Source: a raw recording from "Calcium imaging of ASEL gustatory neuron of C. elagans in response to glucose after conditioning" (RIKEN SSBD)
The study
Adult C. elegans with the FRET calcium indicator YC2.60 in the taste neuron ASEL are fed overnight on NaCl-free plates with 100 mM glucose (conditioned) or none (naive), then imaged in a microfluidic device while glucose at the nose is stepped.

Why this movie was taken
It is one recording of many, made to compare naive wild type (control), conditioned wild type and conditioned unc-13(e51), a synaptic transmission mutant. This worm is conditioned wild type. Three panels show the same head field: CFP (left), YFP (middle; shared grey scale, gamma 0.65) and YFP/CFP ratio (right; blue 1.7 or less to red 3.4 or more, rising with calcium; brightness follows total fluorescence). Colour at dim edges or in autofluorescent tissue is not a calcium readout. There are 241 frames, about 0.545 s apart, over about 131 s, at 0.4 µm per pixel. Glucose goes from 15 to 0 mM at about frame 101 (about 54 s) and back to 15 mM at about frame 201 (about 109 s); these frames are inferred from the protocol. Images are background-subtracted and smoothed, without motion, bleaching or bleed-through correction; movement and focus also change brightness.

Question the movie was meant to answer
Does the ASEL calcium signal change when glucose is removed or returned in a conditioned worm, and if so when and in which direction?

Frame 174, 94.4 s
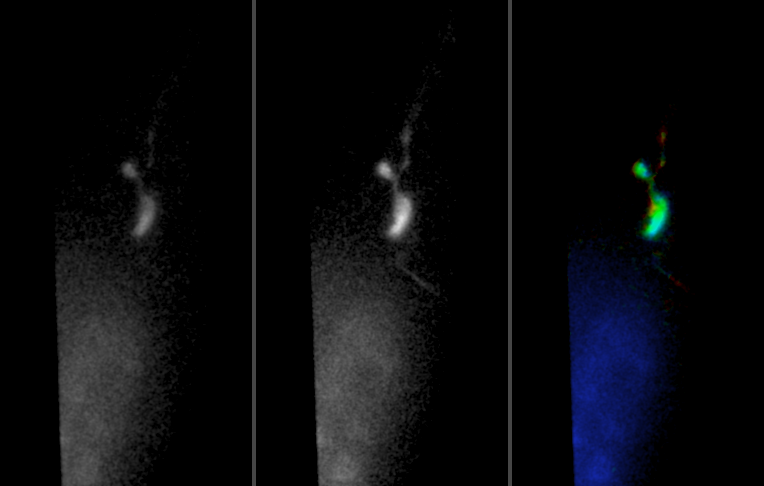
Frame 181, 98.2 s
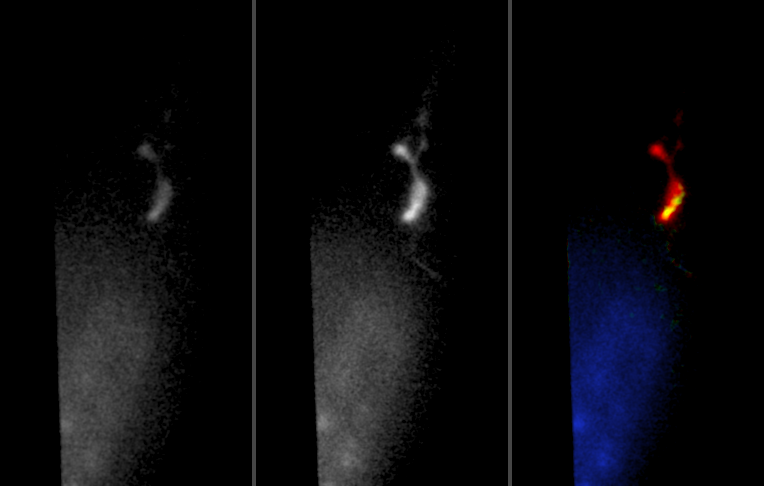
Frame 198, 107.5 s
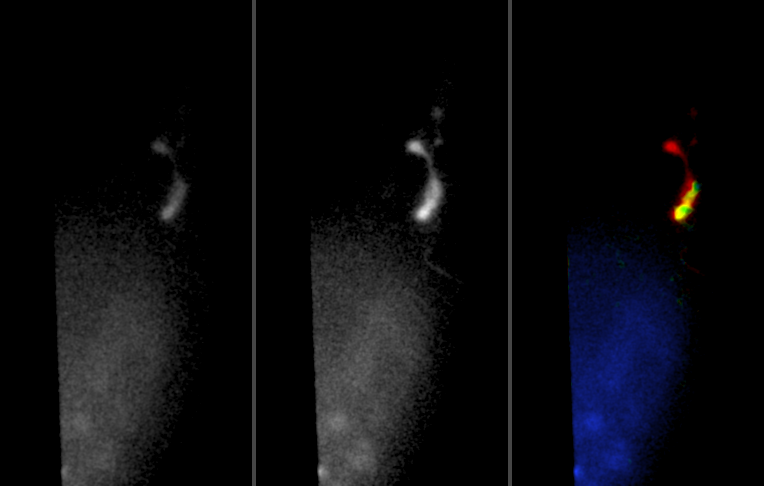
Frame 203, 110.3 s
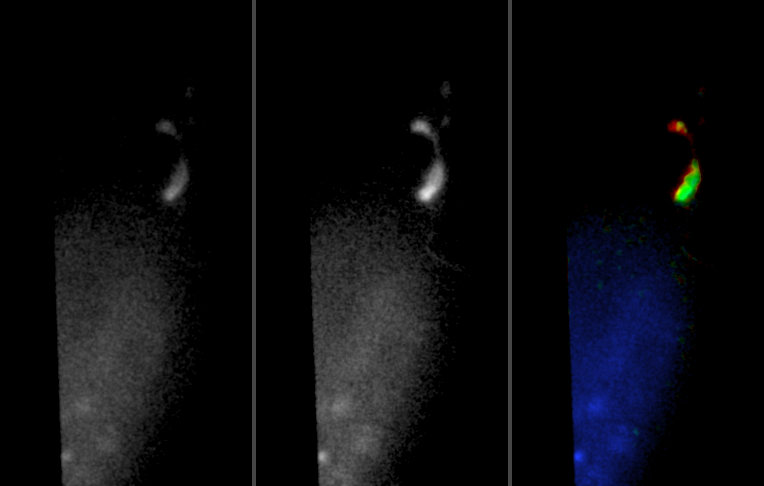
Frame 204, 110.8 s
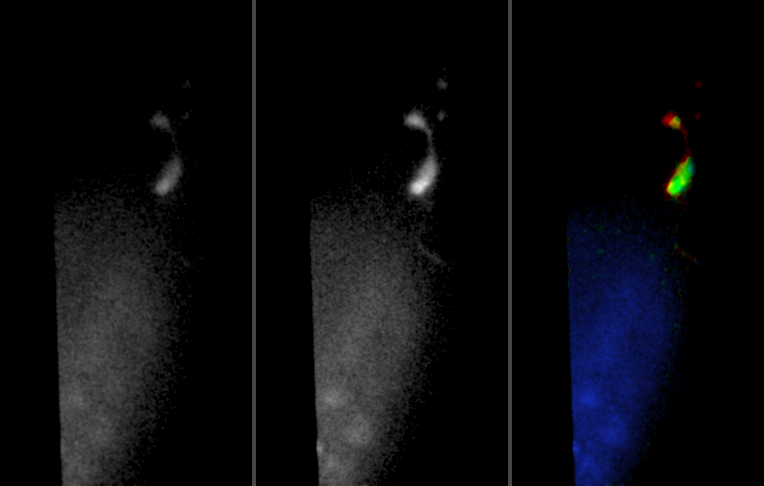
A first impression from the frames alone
ASEL moves to a raised calcium level late in zero glucose and its low points keep climbing after glucose returns. Seen: the cell-body ratio is about 1.9 at 91.2 s, peaks near 3.4 at 99.3 s and stays high until about 107 s. Later low points rise in steps: about 2.35 at 112.4 s, 2.5 at 123.4 s and 2.7 at about 128 s. The gut ratio stays low. In the other recordings compared in the notes, ASEL falls and stays low after glucose return, so this is the opposite. Inference: tens of seconds without glucose may raise excitability, or successive transients may summate because clearance or buffering is loaded. A plateau potential is another guess. The 91 s low argues against slow reporter drift before that time. Loss of CFP or a focus change after 95 s is not excluded, and the event happens once.

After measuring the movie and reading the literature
One worm's taste neuron stays active when sugar returns
In 1 of 6 recordings the ASEL taste neuron fluctuates throughout, shows one real calcium rise late in zero glucose and does not quieten below its starting level when glucose returns, but whether it truly moved to a higher level cannot be decided because a slow drift in the colour ratio could produce the excess.

The tests that would decide this claim, a calcium-insensitive reporter, sham switches and a flow marker, cannot be run on these files. So the raised level stays undecided; what follows is what one worm shows.

In the source study ASEL becomes active when glucose is removed and on average quietens rapidly when it returns (PMC10503759). Among the six movies opened, the four other conditioned worms, one of them unc-13, drop to 0.71-0.89 of baseline after return. The naive worm drops slowly to 1.13. This worm is at 1.23.

The late rise is real in part. Ratio climbs from 1.97 at 91 s to 3.29 at 99 s. Summed over the cell, CFP falls 31% while YFP rises 19%, like the removal responses of four other movies, and the anterior lobe follows. But the head moves at that moment, and this worm's two channels are only weakly antiphase overall (-0.22, against -0.64 to -0.93).

Two rising minima, 2.43 and 2.60, are confirmed; the third was not detected as separate. Earlier local minima had reached 2.44 and 2.42, and three rising minima occur in 18% of surrogates.

Evidence for a higher level is mixed. Uncorrected, the period after 92 s is unusual (P = 0.003-0.008 for the cell, window chosen by eye). But gut YFP/CFP drifts up 16%. Sharing the whole drift removes the excess in the cell (P = 0.08-0.16); sharing half leaves it marginal (0.02-0.05); the lobe remains marginal even after full correction (0.03-0.06). Against applying the drift, this worm's floor is flat to 91 s while the gut has already drifted 11%.

What separates the worm more clearly is the missing sharp response at removal: whole-cell signals change by 3% or less, whereas five of five others jump. I favour an ASEL weakly coupled to the stimulus that keeps fluctuating. Nose position, failed flow and cell state are untested. Summation is unlikely because the ratio falls from 3.15 to 2.40 in about 5 s. A real change of state remains possible.

Processing could contribute. The files are single-field, 8-bit, background-subtracted frame by frame, smoothed and clipped at zero, without bleaching correction. Subtraction or spectral drift could make the slow excess; it would not easily make the antiphase rise. The recording ends 22 s after return, so persistence is unknown.

Nearest opened work is the source paper; all-or-none, probabilistic ASEL responses to salt (PMC6401061) offer a precedent for failed responses. What is left as new is one exceptional worm.

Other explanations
1. Real late change of ASEL state (raised excitability, plateau, lost glucose suppression), about 28%. For: uncorrected surrogates, flat floor to 91 s, lobe follows and stays unusual in part even after full drift correction (late period P 0.03-0.06). Against: one event; core excess vanishes with drift correction; no locked response. Mechanism untested.
2. Calcium summation through slow clearance, about 4%. Against: ratio falls 3.15 to 2.40 in about 5 s at 107-112 s; rising minima in 18% of surrogates.
3. Focus, motion or CFP loss making most of the rise, about 7%. For: the cell moves and changes shape at 93-97 s; core CFP and YFP both fall; weak overall antiphase (-0.22). Against: opposite whole-cell changes at 91-99 s, in soma and lobe together; zero-lag motion correlation 0.17-0.25.
4. Delayed or weak glucose response, about 6%. For: rise from about 58 to 66 s, fall near 109 s. Against: return to the 1.97 floor at 91 s in zero glucose.

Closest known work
Nearest: PMC10503759, opened by passages: same cell, sensor and steps; reports an average drop on return. Left as new: only that 1 conditioned worm lacks both the sharp removal response and the drop. 
PMC6401061, opened by passages: ASEL depolarisation to NaCl is all-or-none with stimulus-dependent probability, a precedent for a failed response; patch clamp and salt, no climbing baseline in passages read. 
PMC8429449, opened by passages: salt responses of ASE and ASH by cameleon, only a small fraction of animals responding in ASH at weak stimuli. 
PMC7322130, not opened (search abstract): background subtraction error can distort calcium ratios; different dye.

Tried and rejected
Pure CFP loss as main cause of the 95 s rise: rejected by whole-cell antiphase, with the reservation that overall antiphase is weak. Repeated frames: none found in 6 movies. Display saturation of YFP: not seen in sampled frames. Growing background error alone: unlikely but not excluded; the gut intercept trend is +2.2 units over the movie, against a scatter of 2.1 and a gut level of about 90-145, and local CFP background is zero at some late times. Surrogate order (AR 3, 6, 10) does not change the outcome. A first script failed and was rerun.

